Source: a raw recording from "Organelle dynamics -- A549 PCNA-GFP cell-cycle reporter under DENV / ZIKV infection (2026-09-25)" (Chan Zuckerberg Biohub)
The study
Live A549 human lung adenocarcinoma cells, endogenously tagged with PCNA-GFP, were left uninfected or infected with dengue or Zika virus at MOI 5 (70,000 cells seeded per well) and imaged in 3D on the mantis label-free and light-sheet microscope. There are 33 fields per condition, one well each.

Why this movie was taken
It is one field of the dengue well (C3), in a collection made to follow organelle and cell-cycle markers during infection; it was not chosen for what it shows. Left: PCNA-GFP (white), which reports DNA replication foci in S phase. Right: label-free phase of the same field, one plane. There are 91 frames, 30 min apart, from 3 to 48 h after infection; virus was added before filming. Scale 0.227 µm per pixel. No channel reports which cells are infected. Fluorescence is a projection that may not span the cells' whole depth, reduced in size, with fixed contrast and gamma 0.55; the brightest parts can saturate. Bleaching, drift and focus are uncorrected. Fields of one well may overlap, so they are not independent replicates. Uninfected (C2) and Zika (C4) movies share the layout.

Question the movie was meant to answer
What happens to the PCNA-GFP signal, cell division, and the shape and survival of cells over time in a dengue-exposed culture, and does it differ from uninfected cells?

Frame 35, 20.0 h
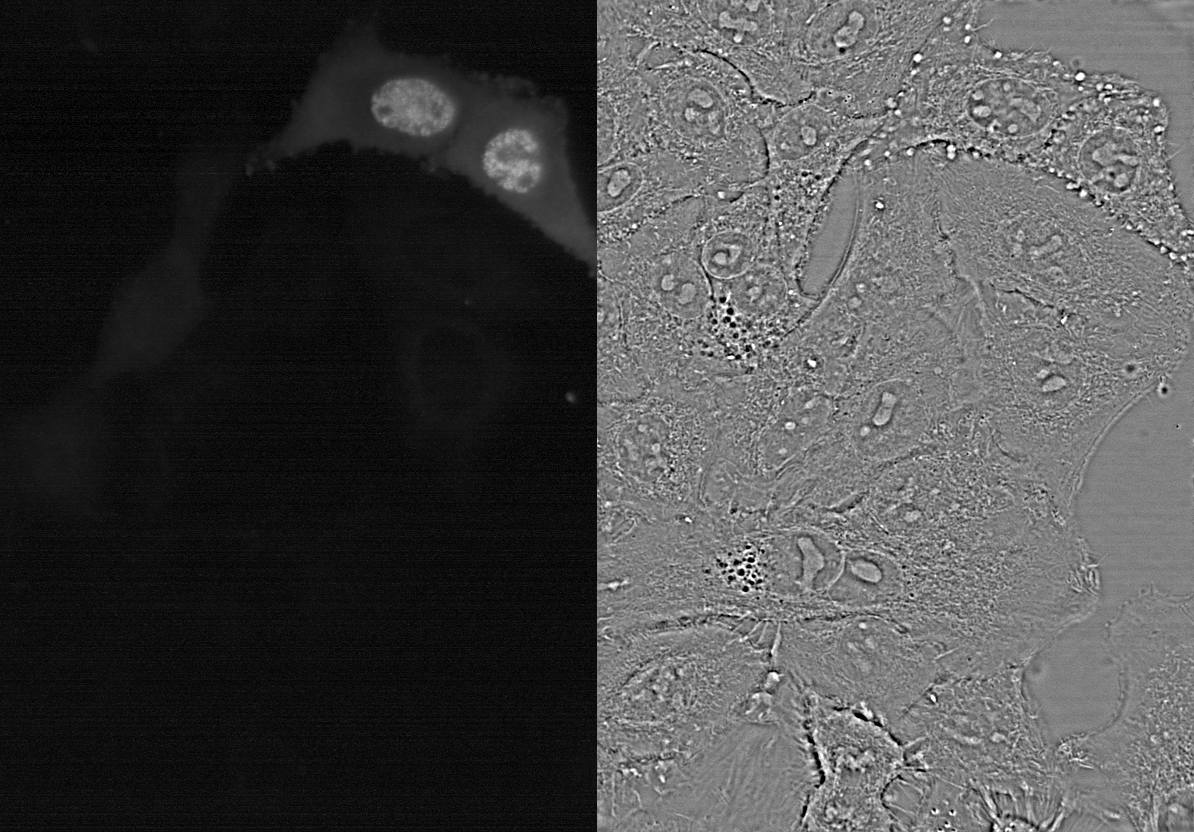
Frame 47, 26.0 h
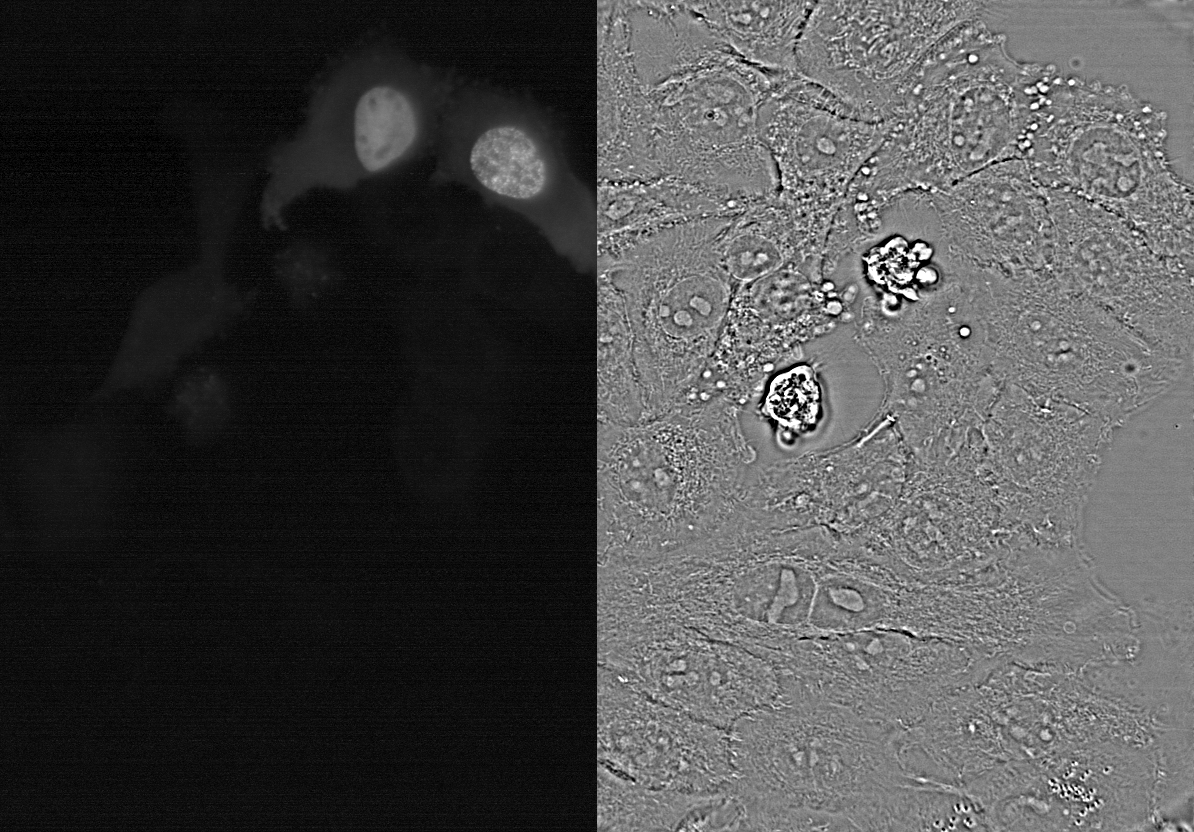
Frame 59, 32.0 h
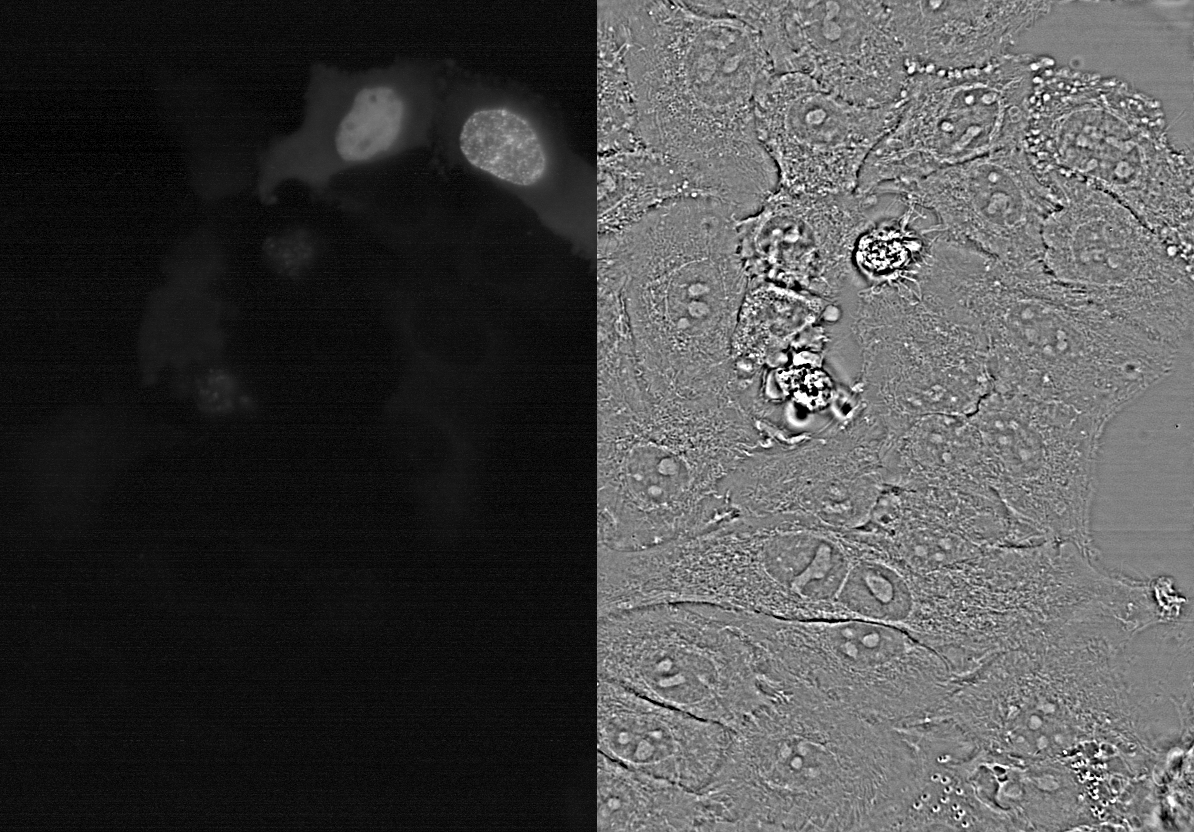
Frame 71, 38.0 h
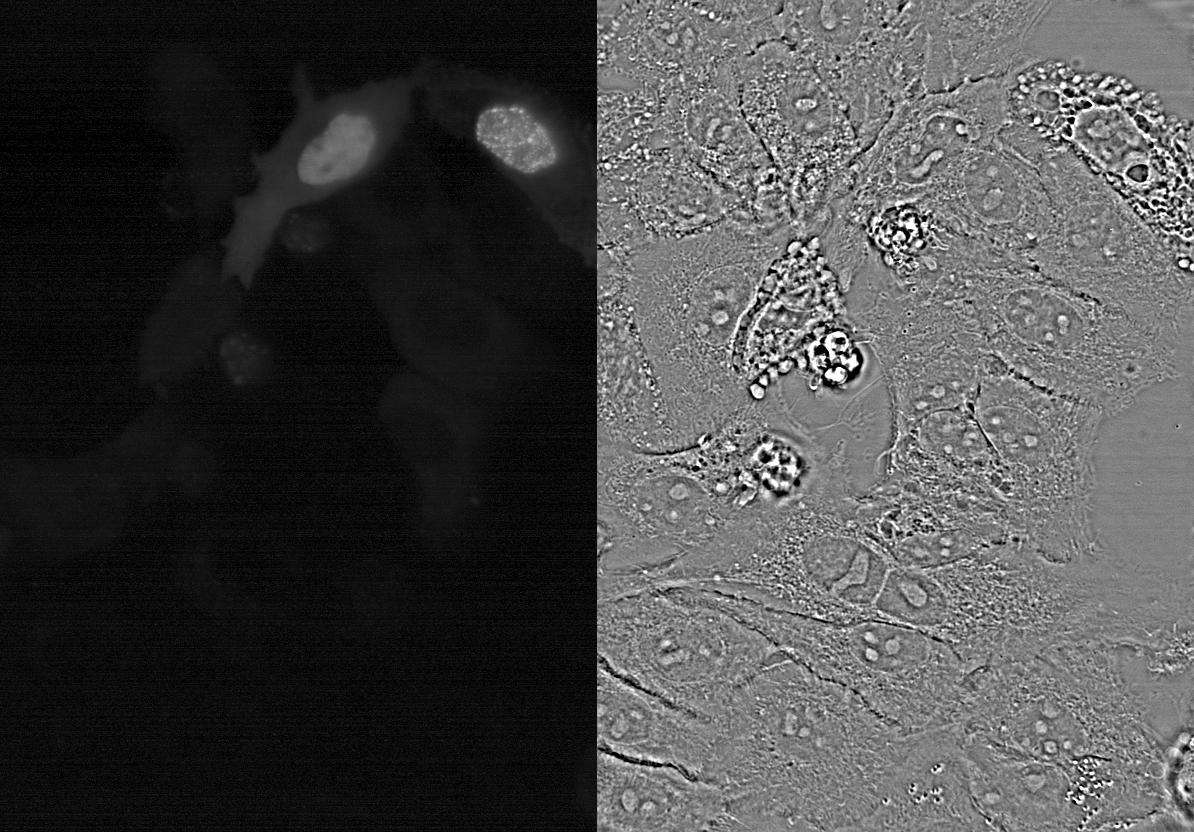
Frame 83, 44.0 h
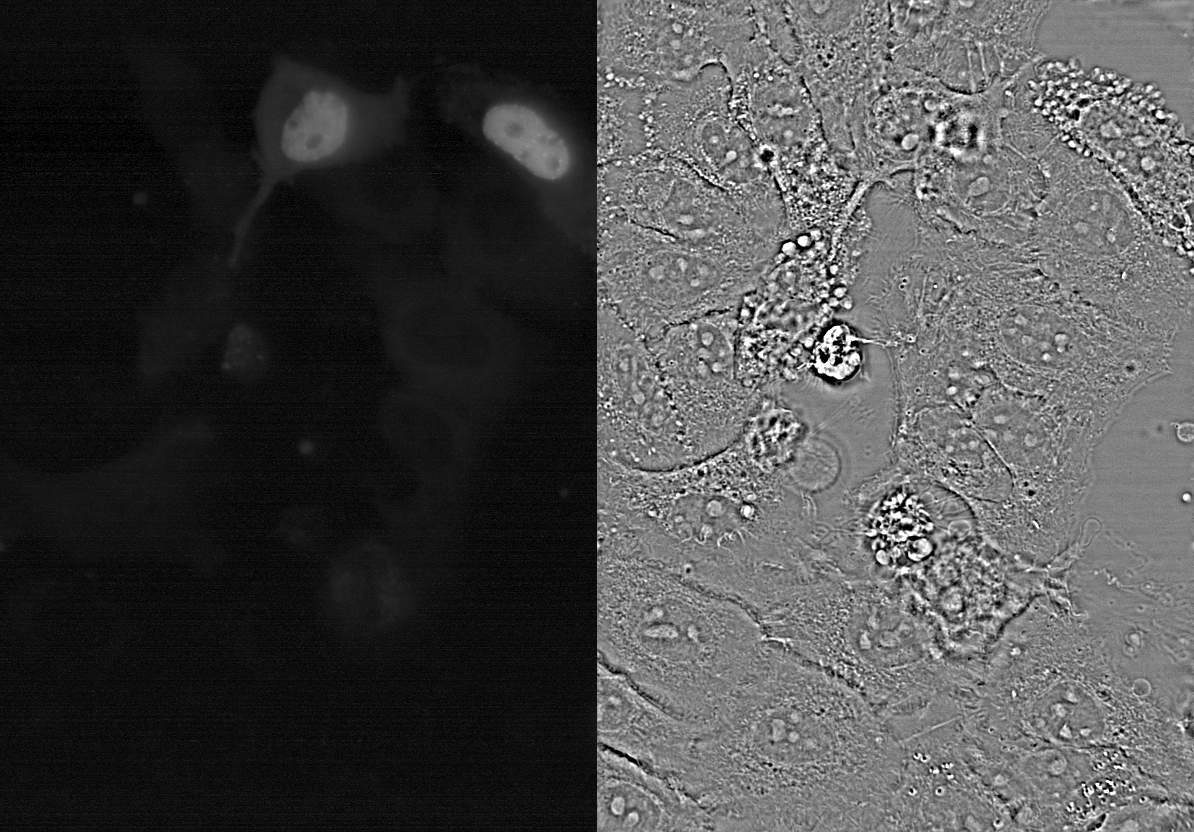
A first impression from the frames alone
Replication foci vanish after about 5 h with no late-S pattern, then PCNA stays smooth for about 26 h without division. Seen: foci appear at 16.0-16.5 h, become fine and even, and are gone by 21.5 h without the rim and coarse clusters its mother showed for about 3 h. The nucleus stays single and relatively small, and PCNA is smooth to 48 h. Known: late-replicating chromatin normally gives rim and coarse PCNA foci. Inference: the cell may have unloaded its clamps with compact chromatin uncopied and entered a stable non-dividing state, rather than a normal G2. A very rapid late S between frames is possible but would be far shorter than the mother's. One uninfected nucleus also stayed smooth for 45 h, so the odd part is the skipped late pattern, not the long smooth state alone.

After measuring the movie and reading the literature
Dengue-exposed daughter cell drops DNA copying midway
In a dengue-exposed culture one newborn cell lost all visible DNA-copying sites about five hours after starting, without the usual last stage, and then stayed undivided for 26 hours; one unrelated cell in the same well did nearly the same, while 16 of 16 uninfected copying phases viewed to their end finished normally.

What could not be tested comes first: DNA content, EdU, infection of these cells, the z-stack, replicate wells, and three other dengue fields. Cause and incomplete copying are therefore inference.

A normal S phase passes from many foci to a fine even texture, then rim and coarse foci as compact chromatin is copied, then sudden smoothness. Here that ending is very regular: 16 of 16 uninfected S ends viewed, 5 of 5 Zika and 7 of 7 early or already advanced dengue-well S phases. A focal index followed from onset in six uninfected cells climbs to 0.25-0.43 before collapsing, 12-16.5 h after onset.

The named daughter breaks the rule. Foci appeared at 16.0-16.5 h, became fine by 19-21 h, and were gone at 21.5 h. The index fell from 0.13 to 0.08, the G1 level, with no terminal climb, and stayed there to 48 h without mitosis. Nuclear edges stayed as sharp as before and its sister showed crisp foci in the same frames. The same projection shows late foci in all the controls, so projection is an unlikely source, though only the z-stack can settle it.

Of three dengue-well S phases begun after 12 h, two lost their strong foci about five hours in: this one completely, an unrelated cell in field 0128 partly, with residual texture and a weak revival before it was lost or dying near 38 h. The third, the sister, kept foci for about 24 h with dips but reached late-like foci. None of 11 uninfected S phases begun after 12 h was abnormal.

The best reading is premature collapse of replication in that cell, possibly because it entered S after dengue exposure. Evidence against a strong version: two of the three cells are sisters, the first was picked for being odd, and the independent test is one cell (1/1 against 0/11, p about 0.08). Another cell in the dengue well ended S normally at about 18.5 h. Total PCNA rose as in controls, and the small nuclear growth (x1.07) is only just below the lowest control. A Zika cell dimmed for one frame and recovered. Long smooth nuclei occur uninfected.

No source paper exists. The nearest paper opened shows PCNA foci dissolving under hydroxyurea. What is left as new is a spontaneous, lasting mid-S loss in a dengue-exposed culture; my ten searches found no report of it.

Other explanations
1. Spontaneous or inherited replication stress unrelated to virus (about 0.35). For: A and B are sisters; one well; A selected. Against: unrelated 0128 cell; 0 of 16 uninfected S ends.
2. Replication goes on with too little bound PCNA to see (about 0.15). For: A's total PCNA rises as in controls; the 0128 cell keeps a texture, revives, and its area grows x1.25, within the control range; B dims and recovers. Against: A is flat at G1 level for 26 h.
3. Light damage (about 0.1). Against: uninfected cells under the same imaging complete S, including some starting at 24-33 h.
4. Very fast late S between frames (about 0.04). Against: the late rise takes hours in controls and about 4 h in A's mother.
5. Focus or projection missing foci (about 0.04). Against: sharp edge, visible nucleoli, sharp neighbour, 54 smooth frames. z-stack not available.
6. Ordinary G2 with delay. Against: no late pattern. But a long smooth state alone is ordinary: smooth nuclei persist for most of the film in uninfected fields.
One-frame dispersal is not dengue-specific: a Zika cell dimmed at 25.5 h and then finished and divided.

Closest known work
Nearest: PMC11765805 (passages opened): PCNA foci dissolve within minutes under hydroxyurea and return on washout. Same: mid-S PCNA loss marks halted synthesis. Left as new: no drug, in a virus-exposed culture, lasting to the end of the film.
PMC9937006 (opened): coronavirus nsp12/nsp13 bind DNA polymerase delta; S-phase arrest. Differs: other virus; no single-cell PCNA time course in the passages read.
PMC3164731 (opened): dengue capsid binds histones and inhibits nucleosome formation; possible route only, nothing on S phase in the passages read.
PMC7260208 (opened): dengue capsid in nucleus and nucleoli within hours; no replication readout in the passages read.
PMC9093132 (opened): Zika in neural progenitors: DNA damage and unscheduled mitosis; a different outcome.
PMC5464964 (opened): endogenous PCNA reporter, quiescence after serum starvation; no exit from mid-S in the passages read.
PMC10359942 (opened): amino-acid or glutamine removal halts cells at any stage; different reporters.
PMC10009890 (opened): review of quiescence.
PMC5364389 (abstract): S-phase damage arrests daughters in G1 through p21.
PMC3447815 (abstract): normal early, mid and late PCNA patterns.

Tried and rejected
Corrected on re-check: my first draft counted 11 uninfected S ends; the sheet holds 16. It grouped both Zika S phases as late starters; only Z2 (14 h) has a sure late onset. It called six dengue S phases already running; one of these began at about 3.5 h, and a seventh normal end (right edge, about 18.5 h) was found.
All tagged dengue nuclei I could see in the two movies were then checked: two daughters born at about 13 h in 0128 never showed S foci (one died at about 20 h), and two main-field daughters left the field in G1; they are not counted.
Multi-Otsu masks selected foci, so areas were discarded and redone. First edge-width run gave NaN, fixed. Automatic end times for B (46 h) and the 0128 cell (26 h) are threshold artefacts; sheets used. Two late Zika S phases cut off by film end. Integrated PCNA does not discriminate. Z1's automatic baseline was contaminated and reset by hand.

